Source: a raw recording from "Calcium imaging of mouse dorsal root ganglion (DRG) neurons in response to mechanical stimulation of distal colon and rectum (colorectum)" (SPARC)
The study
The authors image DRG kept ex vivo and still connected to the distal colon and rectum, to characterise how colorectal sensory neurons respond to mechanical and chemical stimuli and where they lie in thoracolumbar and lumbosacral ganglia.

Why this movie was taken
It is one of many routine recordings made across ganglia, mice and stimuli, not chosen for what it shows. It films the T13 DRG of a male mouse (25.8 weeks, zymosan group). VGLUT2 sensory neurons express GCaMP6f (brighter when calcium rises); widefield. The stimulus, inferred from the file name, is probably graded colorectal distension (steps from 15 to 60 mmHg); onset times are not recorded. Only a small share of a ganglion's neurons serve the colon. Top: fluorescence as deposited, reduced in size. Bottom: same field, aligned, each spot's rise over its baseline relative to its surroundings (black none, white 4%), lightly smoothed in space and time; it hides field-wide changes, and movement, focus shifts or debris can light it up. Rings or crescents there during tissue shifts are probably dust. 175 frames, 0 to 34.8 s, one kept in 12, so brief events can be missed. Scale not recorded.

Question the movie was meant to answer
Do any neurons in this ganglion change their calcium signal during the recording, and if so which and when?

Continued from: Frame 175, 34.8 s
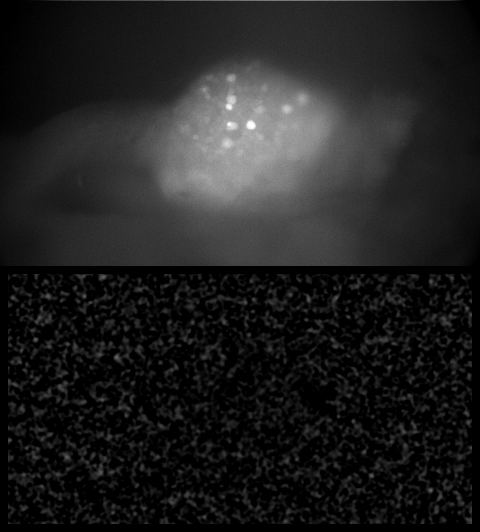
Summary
The T13 ganglion holds sensory somata whose peripheral endings can open mechanically gated channels when tissue is stretched. Spikes invading the soma admit calcium through voltage-gated channels, and GCaMP6f reports it until pumps and buffers clear it. Here, activity was sparse. A soma-sized patch in the lower half, probably a deep neuron, started elevated, declined, rose again by about 4.0 s, peaked near 6.5 s and was nearly gone by about 12.5 s. The flank was raised at about 3 to 9 s, strengthened again by 14.4 s as two unequal adjoining parts, then merged into a band that was gone by 21.8 s and ended below baseline. A neuron near the upper margin gave a weak first signal at about 13.0 to 13.8 s, then one clear bout: it rose at 15.0 s, held at roughly 5% over its surroundings until 16.8 s, fell steeply and kept a slow tail until about 21 s. The ganglion itself was displaced for nearly 5 s at a time, from about 13.4, 19.6 and 26.0 s and farther each time, probably as the colon was distended. No neuron clearly followed that sequence.

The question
Yes, for one neuron. The soma near the upper margin changed its calcium: the frames from 15.0 to 18.0 s show a fast, confined rise, a hold and a decay, and the tissue did not move while it rose. The same spot also brightens in a second distension recording of this ganglion, at another focal depth, but not in its two mucosal shear recordings, so a real cell is more likely than debris. The lower patch (raised at the start, renewed at 4.0 s, nearly gone by about 12.5 s) is a weaker candidate: it has no resolved soma, but it ignores the ganglion's movements. The flank patch, clearest at about 6.4 s and from 14.4 to 18.8 s, is weaker still because its outline kept changing. Colonic drive is not shown. The displacements suggest pressure steps, matching the 5 s steps used in similar work (PMC6513768), yet the upper-margin cell fired only within the one from 13.4 s and was silent in the two larger ones, and the lower patch rose before any step. Brief, weak or deep firing could be missed.

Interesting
1. The ganglion's own movement probably records the stimulus: holds of nearly 5 s at 13.4 to 18.0, 19.6 to 24.4 and 26.0 to 31.0 s grow in size, with a smaller, unclear one near 6.7 s. The other distension recording of this ganglion shows the same staircase, while its shear recordings show a fast rhythmic movement instead. Confidence is fairly high for the timing, lower for which pressure each step was. A logged pressure trace would settle it.

2. The upper-margin cell does not grade with pressure. In the second distension recording it was already bright before the first step and silent during the later, larger displacements. Irregular spontaneous firing, perhaps raised by zymosan, or rapid adaptation could explain this; rapidly adapting mesenteric afferents are common in the splanchnic supply (PMC6288476). Confidence is moderate that it is not a simple pressure encoder. Recording without distension, then silencing the nerve with lidocaine, would separate spontaneous from evoked firing.

3. The flank site stayed below its baseline from about 23 s, although the ganglion moved and returned. That makes sideways movement unlikely; deep cells settling to lower calcium, slow focus drift or bleaching remain. Confidence is low. A calcium-insensitive reference fluorophore and focal stacks would test these.

